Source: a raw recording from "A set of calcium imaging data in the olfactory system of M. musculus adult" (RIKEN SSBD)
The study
Two-photon GCaMP imaging in living adult mice of olfactory sensory neurons and of mitral/tufted cell dendrites in bulb glomeruli, under controlled nasal airflow and odor. Series vary airflow, odor, dilution, and periodic versus continuous flow.

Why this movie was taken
It is one trial of a concentration series in a tracheotomized mouse. It shows the olfactory bulb with GCaMP3 in mitral/tufted cells (dendrites in glomeruli, inferred). The odor is a mixture containing valeraldehyde, 1:8100, inferred from the file label; the file name suggests benzaldehyde too, but proportions are unknown. Artificial sniffing has one cycle per 0.6 s (inferred). Odor times are not recorded; onset near 55 s is inferred from other sampled trials. Both panels show the same 509 x 24 µm strip, 0.66 µm per pixel, enlarged 3x. Top: fluorescence, gray. Bottom: dF/F against the 48-53 s mean, 4 µm blur: black no change, red +30%, yellow +80%, white +150% or more, blue -25%, cyan -50%. 207 frames, 0.106 s apart, each the mean of 3 scans, cover 48.0-69.8 s of a 73 s recording. No motion or bleaching correction; detector offset not subtracted.

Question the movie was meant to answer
Does fluorescence along the strip change around odor presentation, and if so where, when, in which direction, and with any relation to the sniff cycle?

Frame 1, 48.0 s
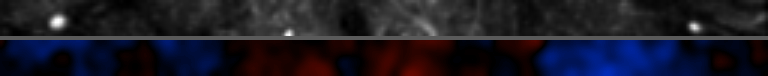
In the olfactory bulb, sensory neurons expressing the same odorant receptor send their axons to shared glomeruli, where they release glutamate onto mitral and tufted cell dendrites. Those dendrites fire and take in calcium, which GCaMP3 reports with a lag of some hundreds of milliseconds. Periglomerular and short-axon cells provide inhibition within and between glomeruli, so odor can lower calcium as well as raise it. Because the trachea is cut, breathing no longer drives nasal flow; the pump does, about every 0.6 s. The trial asks which glomeruli a dilute valeraldehyde-containing mixture recruits or suppresses, and whether they follow that rhythm.

The bulb is probably still odor-free, with dendrites at resting or airflow-driven activity. Diffuse, fibrous neuropil in mid-strip probably belongs to glomerular tufts, while a few compact bright bodies only about 6-8 µm across could be small juxtaglomerular somata, tufted cell somata caught off-center, or overfilled cells. Calcium signal is slightly above its baseline mean in the mid-strip neuropil and modestly below it in a broad patch before the bright body near the far end. This suggests neighboring regions fluctuate separately, through spontaneous or sniff-linked input, though slight tissue movement could contribute. One frame cannot establish a rhythm.

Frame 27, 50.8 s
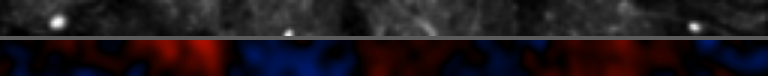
The mitral/tufted dendrites are still in their resting, probably odor-free state, but their calcium already pulses about every 0.6 s, the expected period of the artificial sniff. The pulses are small, roughly 3-6% either side of the mean, and vary from cycle to cycle. The broad patch before the far bright body peaks at 48.8, 49.5 and 50.5 s, mid-strip has one larger pulse of about +15% at 50.0 s, and the patch between the near bright body and mid-strip averages about +15%, locally above +20%, at 50.5-50.7 s. Airflow alone is the likely drive: in other preparations it evoked responses in sensory axons of about half of glomeruli [PMC13116878].

The pulses are not simultaneous. Neuropil around the middle bright body peaks about 0.13 s before mid-strip and the far patch, so now it is falling below baseline while the patch beside it is still high, across a fairly sharp border. That fits separate glomeruli, each with its own sensory input and local inhibition. The compact bodies hold position and brightness, which argues against tissue shift as the source of the rhythm and suggests they are not strongly active.

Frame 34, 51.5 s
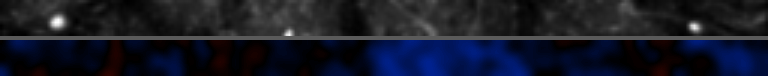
The mitral/tufted dendrites are still at rest, probably before odor, and this interval contains one more sniff-timed pulse that runs through the strip in a fixed order. After a low at 50.9-51.0 s, calcium rises around the middle bright body by 51.1 s, then in the neuropil around the near body and in the patch before the far one at 51.2-51.3 s, reaching only about +10%. By 51.5 s it has faded. The far patch's previous peak was at 50.5 s, so the two are separated by about one artificial sniff, and the middle territory again leads by roughly 0.1 s. A shared volley of airflow-driven sensory input, reaching each glomerulus with its own delay, explains this better than unrelated fluctuations.

The fibrous mid-strip neuropil barely joins the rise, then falls to roughly -10% by 51.5 s, sharply bordered by the far patch. This strengthens the case for separate glomerular territories. The fall could reflect less input or local inhibition; it is no deeper than other resting troughs.

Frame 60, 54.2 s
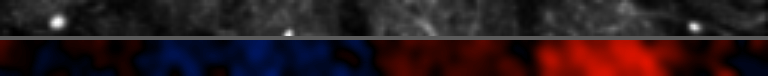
The mitral/tufted dendrites in the patch before the far bright body now take in calcium together. The patch was near baseline at 53.8 s but averages about +20% at 54.2 s, with a core near +30%, and its neuropil is visibly brighter in raw fluorescence. The rise fills a territory roughly 80 µm wide, with a sharp border toward mid-strip. That is the size expected of one glomerulus (median effective diameter 78 µm in adult mice [PMC12686850]), where shared sensory input would excite many tufts at once. The mid-strip neuropil rises only weakly, and neuropil around the middle bright body stays slightly below baseline, so this is not a uniform change in focus or illumination.

Before this, the territories kept pulsing weakly about every 0.6 s, with a shared trough along nearly the whole strip at 53.3 s. The far patch's preceding peak was at 53.6 s, so the new rise falls on its expected sniff phase and is probably an unusually strong airflow-driven pulse. It could also be the first odor response, slightly earlier than the inferred onset; persistence would help decide.

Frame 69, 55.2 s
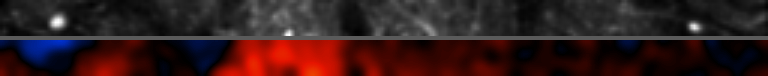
The mitral/tufted tufts around the middle bright body now take in calcium together, while the far patch that led at 54.2 s stays near rest. That earlier burst was already fading at 54.3 s and had largely gone by 54.6 s, so it now looks more like an unusually strong airflow-driven pulse than the start of a sustained odor response.

Much of the strip was slightly below baseline at 55.0-55.1 s. By 55.2 s the middle territory, roughly 80 µm wide, averages about +25%, locally above +30%, and is visibly brighter in raw fluorescence. Its rise weakens sharply at the dark gap before mid-strip, as expected if one glomerulus receives a synchronous volley from its sensory axons. The bright body within it barely changes, so the signal comes from the surrounding neuropil.

The volley comes where this territory's resting sniff pulse was due, but is several times larger than its resting peaks of about +5-8%. With the timing of the inferred odor onset, this makes it the likely first odor response, carried in by one artificial sniff. A small rise of about +10% between the near bright body and the middle territory may be the start of a second response.

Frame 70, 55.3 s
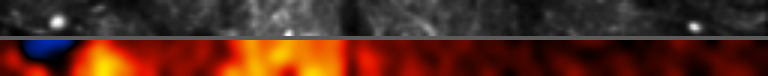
The mitral/tufted tufts of the middle territory keep taking in calcium, and a second group beside the near bright body now joins them. The middle territory roughly doubles its signal in one frame, to an average of about +55%. The second group, about 30 µm wide in this strip, climbs from roughly +10% to +50%, with a core near +80%. Both brighten in raw fluorescence and now clearly exceed every pre-odor pulse, so an odor response is more likely than it seemed at 55.2 s.

Neuropil between the two groups rises much less, to about +15-20%, suggesting separately driven glomeruli, probably with different receptors sensitive to the mixture. Their near-simultaneous, steep rise falls where the middle territory's resting sniff pulse was due, so one artificial sniff probably delivered the odor as a synchronous sensory volley. Mid-strip neuropil rises only to about +10% beyond the dark gap, within its resting pulses, while the far patch stays near rest, arguing against a general focus change. The small dip around the near bright body was already present, so it is not clearly odor-evoked inhibition.

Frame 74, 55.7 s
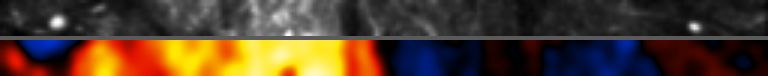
The mitral/tufted tufts of the middle territory receive a second, stronger drive, making sustained odor excitation more likely. Their calcium signal eases to about +45% at 55.5 s, then climbs to about +100% by 55.7 s, with raw fluorescence brightening too. This is probably a second sniff-carried volley adding to calcium left from the first. It comes only about 0.4 s after the first peak, earlier than the resting 0.6 s pulse predicts, as if odor now brings this glomerulus to threshold sooner in the sniff.

The group beside the near bright body instead peaks near +80% around 55.4-55.5 s and declines, and neuropil at the lower edge near that body has a smaller transient of about +25% at the same time. The neuropil between the near and middle groups jumps from about +30% to +70% in the last frame. Different receptor sensitivities or local inhibition could stagger these glomeruli.

Mid-strip and far-patch neuropil slips only a few percent below rest; inhibition is possible, but pre-odor dips were similar. Excitation also reaches roughly 15 µm beyond the dark gap. That fringe pulsed with mid-strip timing before odor, so the gap, probably a vessel shadow, may still mark the border, with the fringe held by another glomerulus or by overlapping tufts.

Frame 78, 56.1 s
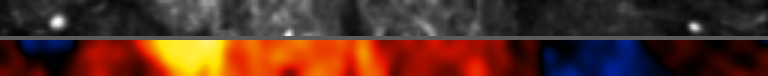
Excitation now passes between groups of mitral/tufted tufts instead of rising and falling together. The middle territory drops from about +100% to +45%, probably because its sensory volley has ended and calcium is being cleared, perhaps helped by local inhibition. Its troughs at 55.5 and 56.1 s are one artificial sniff apart, so odor now rides on the pulse seen at rest. The group beside the near body fades from about +55% to +20%. The neuropil between them instead climbs to about +110% by 55.9 s and is still near +85%, in a territory about 50 µm wide. This later peak, some 0.1 s behind the middle territory's, supports a separate glomerulus, probably driven by receptors or inhibition that give it a longer delay.

Mid-strip tufts reverse their dip, reaching about +20% by 56.0-56.1 s as their fibrous dendrites brighten, just as the middle territory reaches its trough. This rise is only slightly larger than the strongest pre-odor pulse, so odor drive is probable rather than certain. It stops sharply at the far patch, which stays about 6% below rest and misses its usual pulse near 56.0 s: weak candidate suppression.

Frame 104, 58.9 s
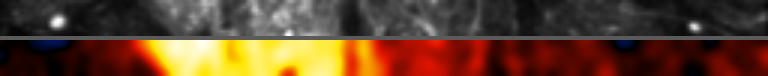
Three neighboring groups of mitral/tufted tufts are now driven once per artificial sniff, making odor the likely driver. The middle territory swings between about +50% and +100% on every cycle, with troughs about 0.6 s apart, so each volley tops up calcium that has only half cleared. The group between it and the near body keeps the same rhythm about 0.1 s later, reaching +130% on average and +150% at its core at 56.5-57.1 s, then slowly weakening to peaks near +117%. The group beside the near body stays only about +10-15%, so its main response was transient, perhaps through adaptation or inhibition.

Mid-strip tufts now pulse too, at peaks of about +26% at 56.7 s and +30-34% from 57.3 s, well above any pre-odor pulse. They peak as the middle territory reaches its trough, almost half a cycle behind it; at rest the lag was only about 0.13 s. Odor therefore spreads glomeruli apart in sniff phase, which could carry information on odor identity. The far patch remains about 6% below rest until 56.9 s, with one or two muted pulses, then recovers to pulses of +10-18%, so any suppression was weak and lasted little more than a second.

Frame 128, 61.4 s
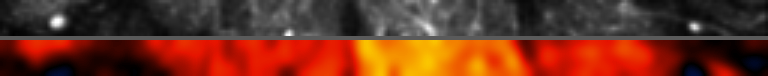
The mitral/tufted tufts of the two strongly excited groups now lose their drive, while mid-strip stays active and the far patch bursts. Through 60.6-60.7 s the middle territory still swings between about +53% and +100% on each 0.6 s sniff, and the group beside it between about +75% and +110%. The next volley, at 61.1 s, is stunted: the middle territory only recovers to +66% and its neighbor does not recover at all. Both then fall to about +30% by 61.4 s. Odor-driven volleys have therefore weakened or stopped, perhaps because odor delivery ended.

Mid-strip tufts have meanwhile been building up. Their sniff pulses peak at about +40% at 59.1 s and +46% at 60.3 s, always near the middle territory's troughs, and reach +56% at 61.4 s, their strongest yet. This looks like a slowly recruited odor response, perhaps helped at the end by release from interglomerular inhibition. The far patch pulses to about +20-25% at 59.0-59.6 s, weakens to near rest, then jumps from -6% at 61.0 s to about +30% at 61.4 s. Its peak is only modestly above its pre-odor burst, so airflow-driven input remains possible. Opposite changes in neighboring territories argue against a uniform focus shift.

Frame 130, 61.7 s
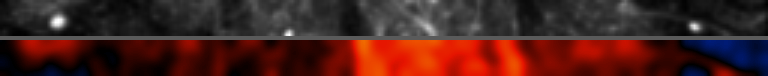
The mitral/tufted tufts of the two formerly strong groups now come almost to rest: both fall from about +30% at 61.4 s to roughly +10% at 61.7 s, with no new upstroke. The 0.6 s rhythm predicts a trough near 61.6 s, so the fall itself could be sniff-timed. Its depth, well below the middle territory's earlier +45-55% troughs, supports the idea that odor volleys have weakened or stopped and calcium is being cleared.

Mid-strip and far-patch tufts fall too, from about +56% to +33% and from +31% to +15%. So the latest drop is largely shared, probably the end of one airflow cycle's input. Mid-strip nevertheless stays the most active. Neuropil around the near body is also raised, locally about +20%; this is not the group beside it that answered odor onset, which has returned to within a few percent of rest, but probably another glomerulus becoming active late.

Beyond the far body, neuropil dips to about -10% above a thin process while staying raised below it. The dip is no deeper than this neuropil's trough one sniff earlier, so it is probably part of the ordinary cycle.

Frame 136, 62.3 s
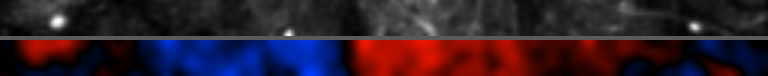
The mitral/tufted tufts of the two formerly strong groups now fall below rest, so their odor excitation ends in an undershoot. The middle territory slips under baseline at 61.8-61.9 s with the group between it and the near body, and both reach about -12 to -14% by 62.3 s. Pre-odor troughs reached -10%, but each lasted only a frame or two, whereas this fall continues for about 0.4 s and covers the two territories that had been most excited. Post-odor suppression is therefore likely, perhaps from lingering periglomerular inhibition, intrinsic hyperpolarization, or adapted sensory neurons no longer answering airflow.

Mid-strip tufts meanwhile rebound from about +28% to +47% at 62.0 s, then fall to about +20%. This peak comes 0.5-0.6 s after the one at 61.4 s, as expected if sniffs still drive them. The far patch and the neuropil around the near body pulse to about +15-20% around 62.0-62.1 s too, suggesting shared airflow input that the suppressed territories no longer follow. The small group that answered odor onset stays at rest. These opposite changes argue against a uniform focus shift.

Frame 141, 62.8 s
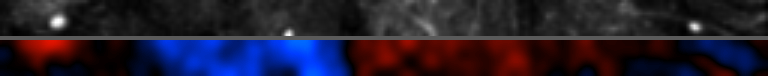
The mitral/tufted tufts of the two formerly strong groups stay below rest for a whole further sniff cycle, so post-odor suppression is now better supported. The middle territory deepens smoothly from about -14% to -19%, locally beyond -25% between its bright body and the dark gap, and the group beside it reaches about -17%. With the undershoot now about 1 s long and no upstroke, it is not a single sniff trough; the airflow pulse these tufts showed at rest has itself disappeared. Lingering inhibition, intrinsic hyperpolarization or adapted sensory input all still fit.

Other tufts still follow the pump. Neuropil around the near body averages about +14% at 62.6-62.7 s, locally more, then falls back by 62.8 s, roughly 0.6 s after its previous peak. Mid-strip tufts have a small pulse at 62.6 s, to about +18%, and the far patch one of about +11%. Mid-strip then drops to +9%, so its late activation is fading while its rhythm continues. Neuropil beyond the far body dips again, one sniff after its last trough and by a similar amount, so it too is probably pulsing with airflow.

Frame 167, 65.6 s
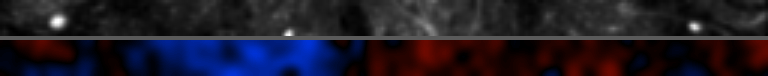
The mitral/tufted tufts of the two formerly strong groups remain suppressed for over 3 s, making a lasting post-odor state the best reading. From 62.8 to about 64.2 s both hold almost flat near -18 to -21%, without their resting sniff pulse, while their neighbors keep pulsing every 0.6 s. Movement, bleaching or a focus shift would not silence the pulse only here. Small sniff-timed bumps reappear in the middle territory at 64.3 and 64.8 s, and by 65.0-65.6 s both groups have eased to about -12 to -18%, so recovery has begun.

Loss of airflow-driven sensory input would lower both the pulse and the resting level it maintains. Adapted sensory neurons could do this, as could periglomerular inhibition that shunts the input; other imaging supports adaptation both in the periphery [PMC4585128] and within the bulb [PMC8474650].

Mid-strip tufts pulse to about +22% at 63.2 s, locally above +30%, so I was too early in calling their activation nearly over at 62.8 s. The neuropil around the near body rises too. Later mid-strip pulses are only about +5-9%, and by 64.2 s most neuropil outside the suppressed groups fluctuates around baseline.

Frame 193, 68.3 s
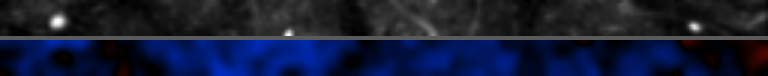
The mitral/tufted tufts of the far patch have one stronger sniff-timed pulse while the two formerly odor-excited groups slowly recover. The patch pulses about every 0.6 s, at 66.2, 66.8, 67.5 and 68.0 s; the third reaches about +14%, with brighter raw neuropil, and the others +6-8%. In its roughly 80 µm extent and sharp borders this pulse matches the one at 54.2 s, though it is smaller. This glomerulus therefore probably answers airflow with variable strength, which weakens the release from inhibition suggested at 61.4 s.

The two suppressed groups are still below rest about 6 s after their undershoot began, but less so: the middle territory lies mostly between -9 and -18%, and its neighbor between -8 and -14%. The middle territory's 0.6 s pulse is also returning, to about half its resting size and with its usual lead over mid-strip. Returning pulse and rising level together suggest that airflow-driven input is coming back. Mid-strip tufts pulse around a level that sinks slightly, to about -9% at 68.3 s, when most of the strip is low. That shared trough says little about odor-specific suppression.

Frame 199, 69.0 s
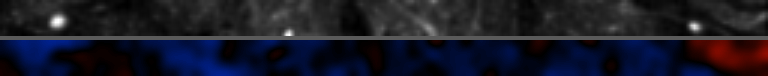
The mitral/tufted tufts along the strip share one weak sniff-timed rise and fall, and the two formerly odor-excited groups now take part. From about -9% and -6% at 68.3 s, mid-strip and the far patch rise only to about +2% and +5% at 68.5-68.6 s, then sink just below baseline by 68.8-68.9 s. The low at 68.3 s was therefore a brief trough. The size is within resting fluctuation and the duration fits one airflow-driven volley.

The middle territory follows with its own earlier timing: it peaks at about -9% at 68.4 s, falls to -14% at 68.7 s and climbs to -4% in the last frame, where it again leads mid-strip. Its neighbor moves similarly, between about -5% and -11%. The pulse that vanished after odor is thus close to its resting size, although both levels are still somewhat low, consistent with sensory input recovering or inhibition fading.

Beyond the far body, neuropil peaks at 68.4 s and begins a new rise at 69.0 s, to nearly +10%. The 0.6 s spacing suits sniff drive; slight depth movement remains possible.

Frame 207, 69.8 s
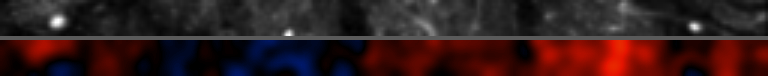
The mitral/tufted tufts of mid-strip and the far patch keep following a repeating drive in the absence of strong odor excitation. Both rise to about +11-13% at 69.2 s, dip slightly below rest by 69.5 s and rise again from 69.7 s. With the peak at 68.5-68.6 s, these continue the 0.6 s pulse present since before odor, supporting the view that pump airflow itself excites these glomeruli. The last volley recruits the far patch most, to about +20% on average and +30% locally, with brighter raw neuropil, so its bursts are probably variable airflow responses rather than odor responses.

The two formerly odor-excited groups pulse as well, from a lower level. The middle territory goes from -2% at 69.1 s to -12% at 69.4 s and back to baseline at 69.7 s, ahead of mid-strip each time as it was before odor. Its neighbor swings between about -3% and -10%, then also nears baseline. Their pulse has therefore returned and their level has nearly recovered, about 8 s after the undershoot began and without overshooting. Recovery from sensory adaptation or fading inhibition would both fit, and the movie ends before it is complete.

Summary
In the olfactory bulb, sensory axons with the same receptor excite mitral/tufted dendrites in shared glomeruli, while local interneurons inhibit within and between them. GCaMP3 reports the resulting calcium with some lag. From 48 to 55 s, dendrites already pulsed by a few percent about every 0.6 s, with a stronger far-patch pulse at 54.2 s. At 55.2-55.3 s, tufts around the middle bright body and beside the near one took in calcium steeply. The near group peaked near +80% and soon faded. The tufts between them rose later, to about +130% by 56.5-57.1 s, while the middle territory swung between about +50% and +100% on every cycle. Mid-strip was recruited slowly, from pulses of about +20% at 56 s to +46% at 60.3 s and +56% at 61.4 s. The two strong groups lost their drive after 60.6 s, probably as odor ended, and fell below rest at 61.8-61.9 s. They lay near -20% until about 64.5 s, without their sniff pulse, then recovered gradually to near baseline by 69.7 s.

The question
Yes, with limits. Fluorescence rises in two neighboring territories, around the middle body and between it and the near body, from 55.2-55.7 s to 60.6 s (see 58.9 s), and then falls below baseline (see 62.8 and 65.6 s). The near group responds transiently and mid-strip gradually. Far-patch pulses are raised at times, but not clearly odor-evoked. The 0.6 s rhythm runs through the whole movie, before, during and after odor, and explains about 95% of the variation in the two strong territories during odor. Glomeruli differ in phase: the middle territory leads mid-strip by about 0.13 s at rest and by almost 0.3 s during odor. In-plane movement stays below 0.3 µm and the bright bodies barely pulse, so movement is an unlikely cause. A trial from the same series (benzaldehyde mixture, 1:900) shows the same rhythm and territory borders. Pump phase was not recorded, so calling this sniff-locking rests on the matching period. Odor causation rests on an inferred onset and one trial, without an odor-free control.

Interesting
1. The two most excited territories fall below rest and lose their airflow pulse for about 2 s while neighbors keep theirs; pulse and level then recover together over about 5 s. Adapted sensory input or shunting inhibition could remove both. Other imaging supports adaptation in the periphery [PMC4585128] and in the bulb [PMC8474650]. In the 1:900 trial the territory between the near and middle bodies also undershoots, even while mid-strip is still excited, so odor offset may not be required. I am sure of the local drop, unsure of its cause. Imaging sensory axons alongside the dendrites, blocking GABA receptors and stopping airflow after odor would separate these.

2. Odor shifts sniff phase in opposite directions: the middle territory pulses about 0.05 s earlier than at rest and mid-strip about 0.1 s later, nearly in antiphase. Stronger input could advance one, and inhibition or weak, slow input delay the other. I am fairly sure of the shift in this trial. Repeats aligned to pump phase, with each odorant alone at several dilutions, would test whether it encodes odor identity.

3. Mid-strip builds up through the odor and is strongest as the main response ends, with pulses continuing to 63.2 s. This could reflect slow odor recruitment, release from interglomerular inhibition, or both; confidence in the cause is low. Trial averages aligned to odor offset, with odor-free and no-flow controls, would help decide.

